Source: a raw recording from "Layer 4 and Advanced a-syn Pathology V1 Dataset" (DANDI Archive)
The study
Alpha-synuclein preformed fibrils, which seed Lewy-like aggregates, were injected into mouse primary visual cortex (V1). Neuronal calcium was then imaged in vivo, in layer 4 at 3-6 months after injection and, in a different mouse line, at an advanced stage of pathology.

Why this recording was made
It is one of many in the collection, a spontaneous activity run in live Scnn1a-Cre:GCaMP8s mouse 1778, 4 months after injection. The file does not say whether this mouse received fibrils or was a control. GCaMP8s, targeted mainly to layer 4 excitatory neurons, brightens when they fire; it does not label aggregates. Left: two-photon fluorescence at fixed contrast. Right: the same field as dF/F against each pixel's 30th percentile in this clip, black 0% to white +143%; fine speckle is noise and embossed edges are tissue motion. Raw rate 10 Hz; four raw frames are averaged per movie frame (0.4 s), which blurs fast events. The 59.6 s clip covers raw frames 684-1283 of 3000. Frames were rigidly aligned (largest shift 5 px), downsized and smoothed. Spatial scale is not recorded; the view may be rotated or mirrored.

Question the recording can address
What calcium activity, if any, occurs across the labelled cells during a spontaneous run, and how is it distributed in space and time?

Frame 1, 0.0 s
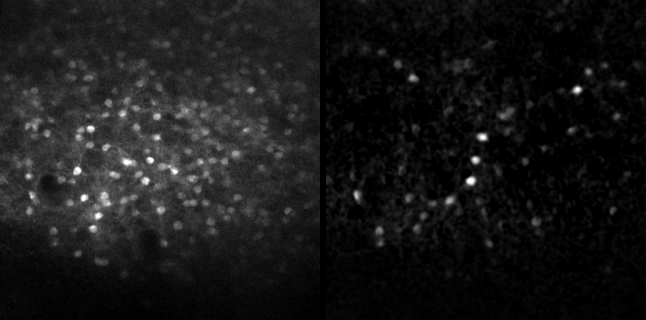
These are mostly layer 4 excitatory neurons in the visual cortex of a living mouse, the cells that normally take thalamic visual input and pass it to other layers through dense local connections. When such a neuron fires, calcium enters through voltage-gated channels and binds GCaMP8s, so a soma brightens quickly and fades over a longer time as calcium is cleared. Here, 0.4 s averaging hides individual spikes. The run asks how these cells fire without a designed stimulus. Alpha-synuclein aggregates could alter synapses or excitability, but this animal's treatment is unknown and aggregates are not labelled, so no activity here can be assigned to pathology.

At the start, the network is sparsely active. Scores of somata carry the indicator amid a haze of out-of-focus cells and neuropil, yet only a handful rise strongly above their own baseline: three near the centre of the labelled population and one far from them, with weaker signals scattered elsewhere. Most neighbours stay near baseline, so this is not a population-wide burst. Bright somata on the raw side need not be firing, since expression and focus also set brightness. The round unlabelled gaps are probably blood vessels. One frame cannot tell whether these calcium signals are rising or decaying.

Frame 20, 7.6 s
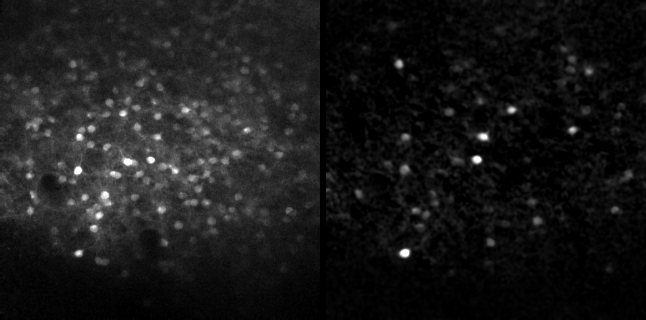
The network stays sparse but its active membership turns over, with different neurons starting and stopping on their own schedules. Of the three central cells, one was already decaying: it fades over the first few seconds, as expected when firing stops and calcium is cleared. The other two remain far above baseline whenever sampled. GCaMP8s signals normally decay within about a second or so, so these two are probably firing repeatedly, although a slow focus shift or abnormally slow calcium clearance is not excluded.

Elsewhere, a distant cell peaks early, sinks by 6.4 s and rises again by 7.6 s, suggesting a second bout. A neuron at the lower border of the labelled population stays near baseline until about 5 s, then brightens strongly. Around 4 s, one soma brightens together with a thin process, probably its dendrite. Neighbours do not follow in an orderly sequence, so no travelling wave is evident; separate inputs reaching individual cells probably drive this pattern.

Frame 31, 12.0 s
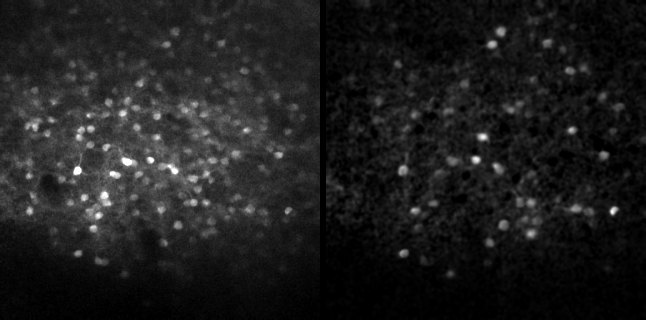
The network moves from a few strongly active neurons toward a broader, weaker pattern. A first weak diffuse rise passes at 8.4-8.8 s, then subsides by 10.0 s. The lower-border neuron and the distant cell with a second bout fade over several seconds, slower than GCaMP8s alone should decay, so their firing probably tapers off. Of the two persistent central cells, one sinks close to its neighbours' level by 10.4 s and recovers by 11.2 s, while the other dips less at the same time. That rebound favours renewed firing over abnormally slow calcium clearance in the first cell, though a brief focus change could explain why the two dip together.

By 12.0 s, cells at several edges of the population have brightened, and a diffuse rise spreads between somata to about 11% above its resting level, leaving some cell-sized spots dark. This probably reflects calcium in many fine axons and dendrites, consistent with a shared input too weak to make most somata fire. A small depth shift could also reveal new cells and alter the haze, so a network-wide event is not established.

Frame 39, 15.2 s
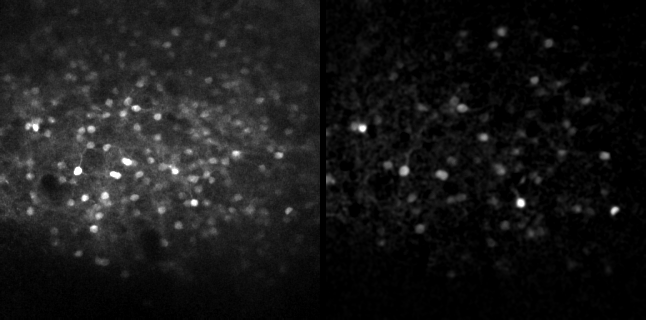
The shared, diffuse signal subsides while a new set of individual neurons takes over. The rise between somata persists through 14.8 s, then drops sharply across much of the population by 15.2 s. This probably marks the end of a roughly three-second episode of raised calcium in axons and dendrites. Most somata stay recognisable throughout, which argues against a large depth shift, but a small, brief one could still contribute.

Firing has meanwhile moved between cells. The two bright central neurons decline, one nearly to its neighbours' level and the other only partly, so their long bout is probably winding down. A neuron below them, modestly raised since the diffuse signal began near 12 s, climbs from 13.6 s and is very bright by 14.8 s, together with a short process that is probably its proximal dendrite; spikes travelling back from the soma could carry calcium into it. A cell at the far side of the population brightens abruptly at 14.8 s, and both outlast the haze. A cell at the opposite edge stays high throughout, probably through repeated firing.

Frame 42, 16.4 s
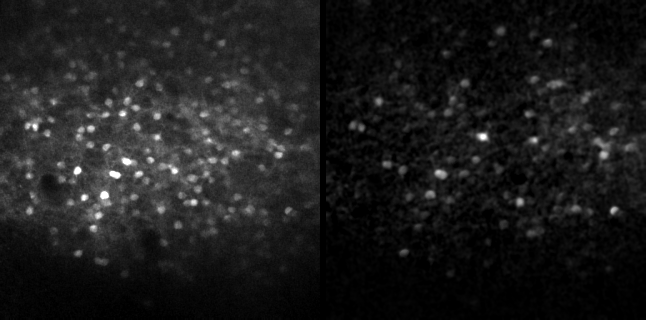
Two earlier leaders fade as a central neuron fires a new bout. The neuron that lit up with its proximal dendrite loses much of its signal over 1.2 s and the dendrite fades first, as expected if spiking slows or stops: a thin process, with its high surface-to-volume ratio, can clear calcium faster than the soma. The far-side cell also roughly halves by 16.0 s, so its short burst has probably ended, while the cell at the opposite edge stays bright until 16.0 s and only then begins to ease.

Meanwhile one of the two persistent central neurons, which had sunk to a moderate level by 15.6 s, jumps within 0.8 s to become one of the strongest signals. This rebound suggests a fresh series of spikes in the same cell, and a second cell nearby rises more weakly. By 16.4 s several somata and the tissue between them brighten toward the opposite edge, possibly a new, more local shared input. However, fine processes vanish elsewhere as new somata appear, so a small depth shift may contribute to both this regional rise and the dendrite's fading.

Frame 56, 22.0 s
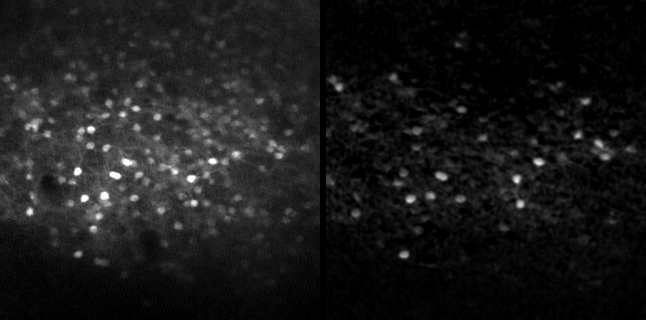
A second broad diffuse episode accompanies firing that keeps passing between individual neurons. The signal between somata rises at 18.0 s and stays about 8-13% above its resting level until 21.2 s, nearly as strong and long as the episode that ended at 15 s, then halves by 21.6 s. It probably reflects another shared input to fine axons and dendrites; a small depth change could add to it.

Within it, cells peak at different times. The central neuron that led at 16.4 s fades over about two seconds after 17.2 s, so its bout has probably ended. A cell at the lower border peaks near 18.4 s and then declines only partly. The neuron that fired with its proximal dendrite at 14.8 s fires again, peaking at 18.8-20.0 s with thin processes lit, then falls by 21.2 s. A nearby cell rises by 20.0 s and stays high, suggesting continued firing, while a third cell peaks briefly near 21.2 s.

The shared signal may set when cells are excitable, but the staggered peaks suggest that separate local inputs decide which ones fire. By 22.0 s another soma appears with a process; streaked texture suggests motion, so its onset is less secure.

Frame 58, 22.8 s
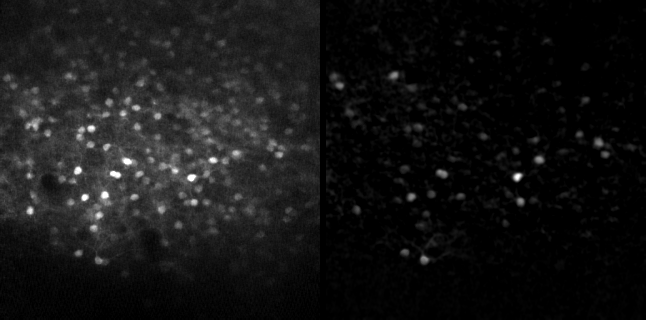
A neuron at the lower border of the labelled population switches on across its soma and branches together, while the weak shared signal around it dies away. This cell stays near baseline through 22.4 s; by 22.8 s its soma has brightened and several thin dendrites fan out into the population. Calcium probably enters the whole visible arbor as spikes travel back from the soma, opening voltage-gated channels along the branches within one 0.4 s sample. The order of soma and dendrites cannot be resolved. Its neighbour fades over the same interval, so the two are not firing together.

Between the somata, the diffuse signal falls steeply, and many moderately active cells dim with it, consistent with a shared drive ending. One mid-population neuron goes the other way, strengthening from 22.0 s and staying the strongest signal, probably by continued firing, as the cell below it declines. Most somata keep their places, but a small depth shift could contribute to the falling haze and the arbor's visibility.

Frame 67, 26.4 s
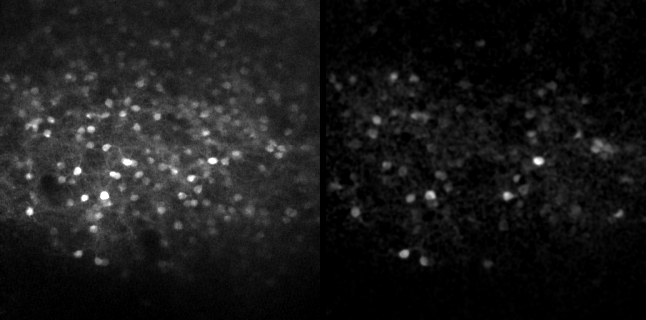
The network falls into a brief lull, then re-engages with a different set of neurons. The lower-border neuron peaks at 23.2 s with its branches still lit, but by 24.0 s its dendrites have vanished and its soma has dimmed, and by 24.8 s little signal remains. This decay fits calcium clearance after a short burst. The previous mid-population leader also weakens, and from about 24.0 to 25.2 s most cells and the tissue between them stay low, although one neuron rises by 24.8 s and stays up.

The diffuse signal returns across the population at 25.6 s. By 26.4 s, a moderately active neuron has become the strongest, and several others have switched on, including the border cell's neighbour, quiet since about 24.0 s. Renewed shared input probably raises calcium in fine processes and pushes some cells past threshold. However, the lull dims nearly everything together and new somata come into view at 26.4 s, so a depth shift could contribute.

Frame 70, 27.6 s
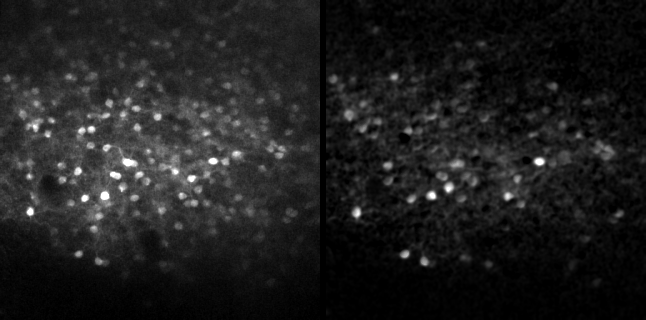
The re-engaged network keeps recruiting cells while several earlier ones go on firing. The mid-population leader stays strongly lit throughout. A second neuron nearer the lower border strengthens by 26.8 s and holds, which suggests repeated spikes in both rather than passive decay. Right beside the second neuron, a cell barely above baseline at 26.8 s rises through 27.2 s to become one of the brightest by 27.6 s, while another close by climbs more weakly. A third strong neuron dims only by 27.6 s, so its bout is probably easing. At the lower border, the bright cell declines slowly as its neighbour strengthens, again without firing in step.

The diffuse signal between somata also grows at 27.2-27.6 s, leaving some cell-sized spots dark, as expected if shared input raises calcium in fine processes without recruiting every cell. However, streaks and one-sided edges now suggest tissue motion, so the weaker rises are less secure than the strong, compact somatic ones.

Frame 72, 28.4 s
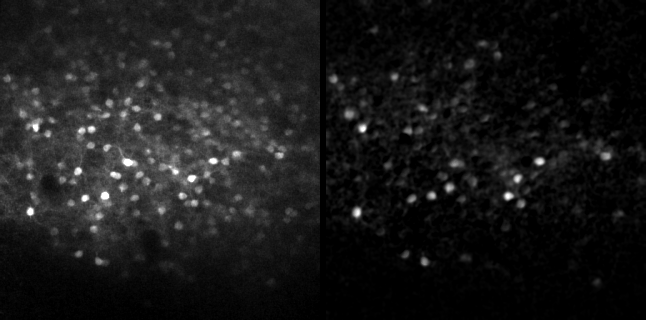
The shared signal subsides while a small local group of neurons fires more strongly. Three neighbouring cells on one side of the mid-population leader brighten by 28.0 s, and a hazy patch with faint streaks appears around them. By 28.4 s the patch has weakened but their somata stay bright. The patch is probably calcium in their dendrites and nearby axons, which clears faster than somatic calcium; their near-joint rise suggests a common local input or mutual excitation, though 0.4 s sampling cannot show which cell led.

The two neurons that strengthened together earlier dim, as does the bright lower-border cell, so their firing is probably easing. Far from this group, a cell near one edge of the population climbs through both samples to become very bright, and another at the opposite side strengthens by 28.4 s. The diffuse signal falls broadly while these somata hold or rise, consistent with fading shared input. The motion-like streaks also lessen, so part of that fall may be tissue settling.

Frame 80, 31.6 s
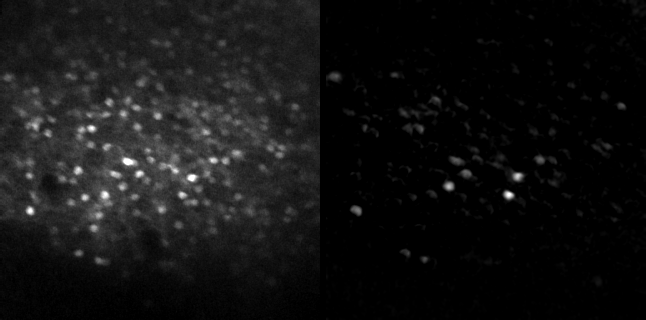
The local group breaks up as its members follow separate courses. One member fades steadily from 28.8 s, and a weaker cell beside the group loses most of its signal by 30.0 s. Another dips at 28.8 s, then strengthens to a peak around 30.4-31.2 s, while the third stays well above baseline. A lasting common drive would not easily produce this split, so any shared input was probably brief, and the two persistent cells probably keep firing.

Elsewhere, a mid-population neuron dims until 30.0 s, jumps by 30.4 s and stays very bright at 31.2 s, suggesting a new burst; a neighbour rises more gradually alongside it. A cell at the far edge peaks near 30.0 s. The two lower-border cells rebound together at 29.2-29.6 s, one with a short branch lit at 29.2 s, before fading, so this pair probably fires another brief burst.

Weak diffuse signal returns from 29.6 to 30.8 s, strongest at 30.4 s, and drops by 31.2 s, perhaps another short shared input. At 31.6 s, tissue motion blurs the somata and leaves one-sided edges, so the final general dimming cannot be read as silencing.

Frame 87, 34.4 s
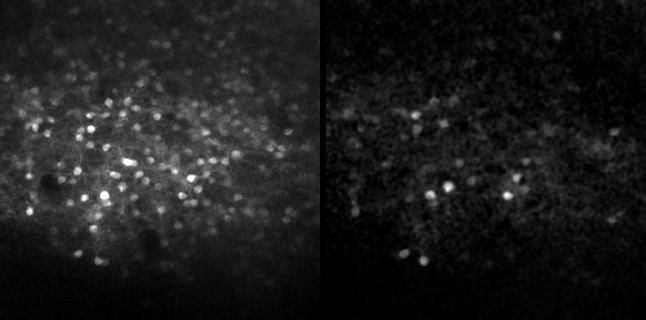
The network spends about two seconds in a second lull, then re-engages with shared input and a new mix of cells. Once the motion eases at 32.0 s, most somata and the tissue between them stay low through 33.6 s, so the dimming at 31.6 s probably did include real quieting. Two mid-population neurons decline slowly but remain above baseline, suggesting that their firing tapers rather than stops. The two lower-border cells brighten at 32.8 s with a faint patch, probably nearby dendrites, so brief local firing continues within the lull.

By 33.6 s a cell on the far side from that border rises, before the diffuse signal returns at 34.0 s and grows at 34.4 s. As the haze builds, a previously quiet neuron switches on, its fading neighbour jumps to become one of the brightest, and the lower-border pair strengthens. Shared input probably pushes these cells past threshold, while most others rise only weakly. Somata stay in place, but a small depth shift could add to the haze.

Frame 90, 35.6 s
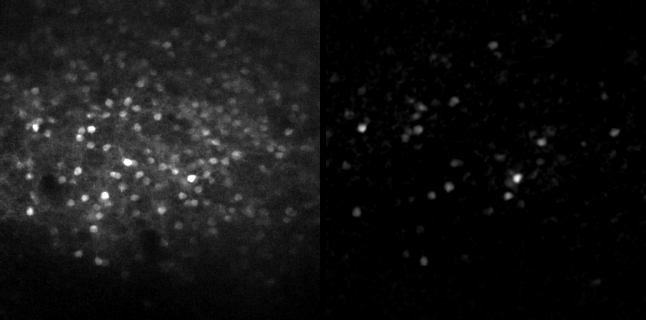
The shared input ends after little more than a second, leaving a sparse set of firing neurons. The diffuse signal is strongest at 34.4-34.8 s, thins by 35.2 s and is almost gone by 35.6 s, while many somata hold part of their signal. Fine axons and dendrites probably clear calcium faster than cell bodies. The somata keep their places, but a slight depth change could add to so uniform a fall.

At its height, the neuron beside one of the bright cells jumps by 34.8 s, with a hazy patch around it that is probably local dendrites and axons. The patch shrinks while the soma stays the strongest through 35.6 s, so it probably keeps firing as its neighbour fades. Another cell lights up with thin branches at 34.8 s; the branches vanish by 35.2 s but the soma persists. A cell at the far edge also switches on and stays high. The two neurons boosted earlier and the lower-border pair decline, so their bouts are probably ending.

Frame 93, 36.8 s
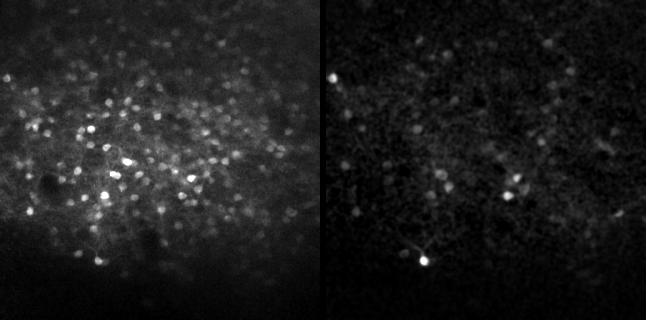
A lower-border neuron fires a new burst during the quiet gap, before shared input returns to the wider population. Its soma and several branches light up together at 36.0 s, while the tissue around most other cells is still dark. This repeats the whole-arbor pattern seen at 22.8 s, probably in the same cell, and again fits spikes travelling back into the dendrites. The branches fade by 36.4 s as the soma holds, then reappear at 36.8 s with a brighter soma, suggesting a second burst. Its neighbour rises only weakly at 36.8 s.

The diffuse signal begins faintly at 36.4 s and spreads across the population by 36.8 s, probably calcium in fine axons and dendrites, though a slight depth change could add to it. A cell at the far edge switches on abruptly as the signal spreads, while the edge cell active at 35.6 s has faded. The mid-population leader declines slowly as the cell beside it strengthens to overtake it, so these close neighbours again keep separate firing schedules.

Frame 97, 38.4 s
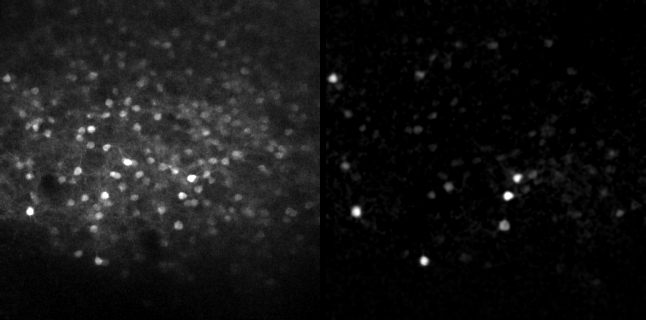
The shared input flickers and then ends, and firing narrows to a few neurons, one of which lights a long process. The diffuse signal dips at 37.2 s, recovers fully at 37.6 s and collapses across most of the population by 38.4 s, leaving a weak patch beside the mid-population pair. Two short inputs in succession, or one interrupted by a brief focus change, could give this double rise.

A neuron near the population's edge, weak at 37.2 s, is very bright by 37.6 s, with a thin process extending many soma-widths inward and a shorter one on its other side. These are probably dendrites filled with calcium by back-propagating spikes, although the long one could be an axon. Both fade by 38.4 s while the soma stays bright. The lower-border neuron similarly keeps its branches until 37.6 s, then loses them before its soma dims much.

The former mid-population leader brightens again from 37.6 s, suggesting renewed firing, while its partner stays high. A cell below them appears as a faint ring at 37.6 s, as expected for indicator excluded from the nucleus, and strengthens by 38.0 s. A small depth shift could contribute to the final fall in haze.

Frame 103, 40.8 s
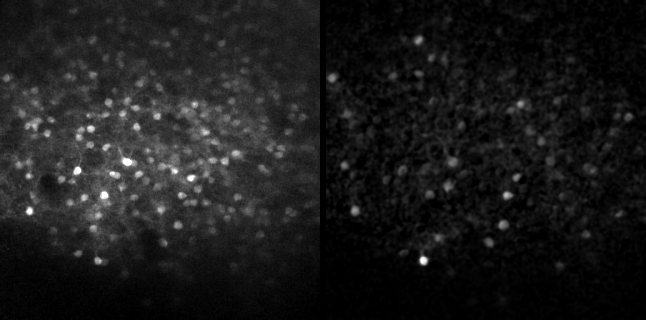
The network passes through a third lull, then shared input returns and re-engages it. Through 40.0 s most somata and the tissue between them stay near baseline. The mid-population pair, the cell below them and the edge neuron that lit its long process fade over about two seconds. That is slower than GCaMP8s alone should decay, so their firing probably tapers off.

The lower-border neuron dims until 39.6 s, then brightens strongly by 40.4 s, suggesting a new burst that again comes ahead of the wider rise. Beside it a compact, branching patch, already present at 39.2 s while this soma is fading, brightens in step with it at 40.4 s. The patch has its own centre and differs from the branches this neuron lit at 36.0 s, so it is probably a second neuron, perhaps partly out of focus, or a cluster of processes, co-active with the first through local input.

The diffuse signal starts weakly at 40.4 s and covers the population by 40.8 s, outlining dark cell-sized spots, probably unrecruited or unlabelled somata among active axons and dendrites. A central neuron and one farther from the border brighten with it. A small depth shift could add to this rise.

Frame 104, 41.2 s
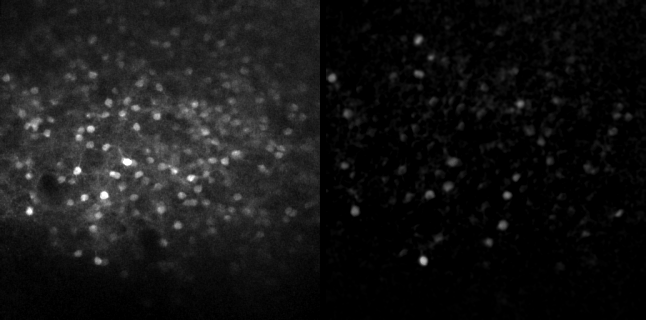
The diffuse signal collapses within one 0.4 s sample of spreading across the population, leaving a sparse set of neurons still holding calcium. The signal between somata returns to its resting level by 41.2 s, and with it go the dark cell-sized spots it had outlined. Most bright somata dim only modestly. Calcium probably clears faster from fine axons and dendrites than from cell bodies, so the somata may be showing the tail of spikes fired during the input, not new firing.

The branching patch beside the lower-border neuron loses most of its signal while that neuron's soma stays the strongest. If the patch is a second cell, as seems likely, its own activity was weaker and briefer, so this is not good evidence that one cell's dendrites cleared before its soma. A few cells go against the trend: one neuron between that border and the centre holds its level, and another on the far side from the border brightens slightly, so their firing may continue. Somata stay in place, but a small depth shift could exaggerate so uniform a fall in haze.

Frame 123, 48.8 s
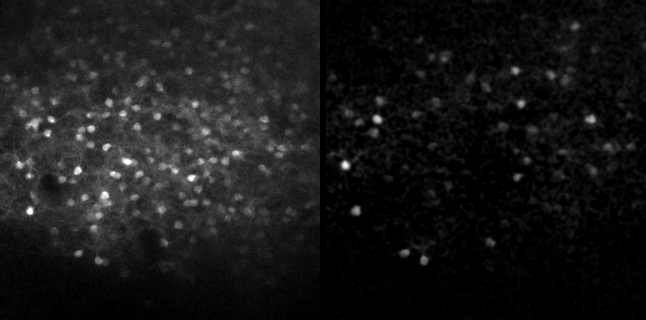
The network keeps alternating between weak shared input and quiet gaps, while neurons along one edge of the population fire strong bursts in turn. The diffuse signal returns at 41.6-42.0 s and rises more weakly near 44.8 and 48.8 s. It is low at 43.6-44.4 s and through most of 45.6-48.4 s, the longest lull so far, though small depth shifts could contribute.

At 44.0 s a neuron beside the lower border lights weakly with branches of its own, at the place of the earlier branching patch, so that patch was probably this cell. At 44.8 s, one edge neuron lights up with radiating branches, probably dendrites filled with calcium by back-propagating spikes. By 46.4 s it has faded and another, already weakly active, flares with long processes while the haze is low, so strong firing does not require the wider rise. Tissue motion makes weak signals unreliable then, but not this one. Its branches vanish by 47.6 s while its soma stays bright, as a close neighbour of the first neuron becomes strong. A third edge cell leads by 48.8 s, with fine branches.

The lower-border neuron fades by 43.6 s, then returns alongside its neighbour at 48.8 s, so this pair is sometimes co-active, perhaps through shared local input.

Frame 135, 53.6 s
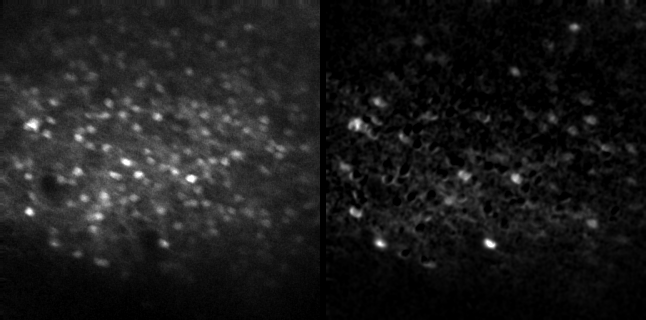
The edge neurons keep bursting in overlapping bouts while shared input comes and goes around them. The third edge cell still lights its branches at 49.6 s. By 50.4 s they have faded but its soma stays bright, so calcium again probably clears faster from thin dendrites. By then another edge neuron has strengthened with a long process running inward, a previously quiet cell has switched on, and a central neuron has peaked. These bouts precede the broad diffuse signal at 51.2 s, which weakly raises many somata and is largely gone by 52.0 s.

The edge somata decline slowly, suggesting tapering firing. The central neuron dims by 51.6-52.0 s and rebounds at 52.4 s, before a more local haze forms around it at 52.8 s. Its new burst therefore did not wait for that haze, which may be its own dendrites and those of nearby cells, or local axons it shares input with. At 53.6 s tissue motion smears the somata, so the stronger haze is unreliable. Two neurons near the lower border, faint at 52.8 s, are climbing by 53.2 s and stand out strongly and compactly at 53.6 s; both probably fired, though motion may exaggerate the rise.

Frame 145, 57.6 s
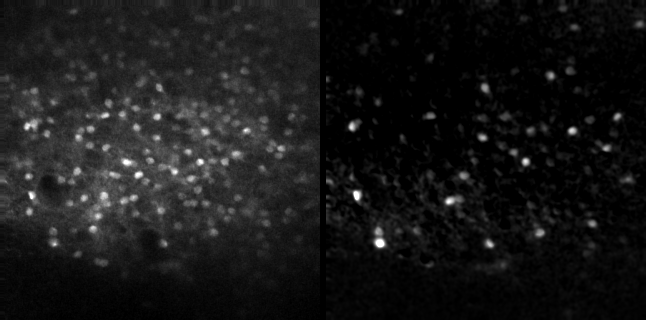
A new set of neurons takes over, several of them active for seconds, against a diffuse signal that has risen again. Between-soma signal stands about 6-10% above its resting level at 53.6-55.2 s, strongest toward the lower border, then falls unevenly to near rest by 57.6 s. It could be another shared input, here more regional. However, it begins with tissue motion, and more cells dim across this change than at any earlier time, so a lasting small depth shift probably contributes to both the haze and the new cast.

The strongest rises are still calcium. The two lower-border neurons remain strong at 54.4-54.8 s once motion eases, and then separate: one stays very bright and fluctuates through 57.6 s, probably by repeated firing, while the other fades by 56.4 s. A cell touching the persistent one rises by 55.6 s and stays moderately active, perhaps through shared local input, although overlapping signal could contribute. A central neuron switches on by 54.4 s and keeps much of its signal, while the cell beside it fades by 55.6 s.

At 55.6 s, several cells toward one side brighten together, then mostly dim by 56.4 s, suggesting a brief local drive. Motion smears 56.8 s, but by 57.6 s an edge neuron has rebounded strongly.

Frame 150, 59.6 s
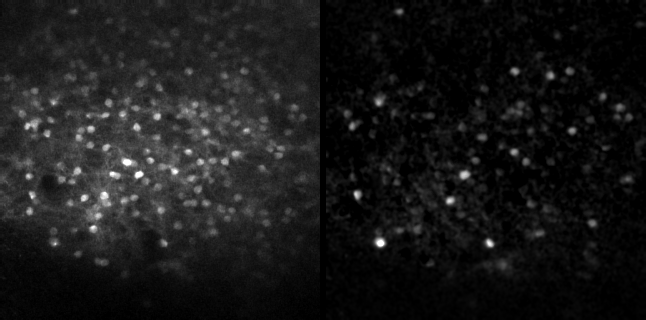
Firing stays sparse to the end of the clip, with cells still changing places one by one. The persistent lower-border neuron remains very bright, now for nearly six seconds, and its level rises and falls over that time, probably through repeated spiking. The cell touching it fades by 59.2 s while its neighbour holds, so its earlier signal was probably its own calcium rather than overlap, and the two are not locked together.

The rebounded edge neuron stays strong until 59.2 s, then dims, suggesting that its bout is easing. A central neuron, modest at first, strengthens by 59.2 s and holds, while the brighter cell near it declines only slowly. Another lower-border neuron dips, then recovers by 59.2 s, probably with renewed firing, and a far-side cell newly stands out at the same time.

Only a weak haze spreads by 59.6 s. Motion streaks at 58.4-58.8 s make faint changes unreliable, so a new shared input is not established.

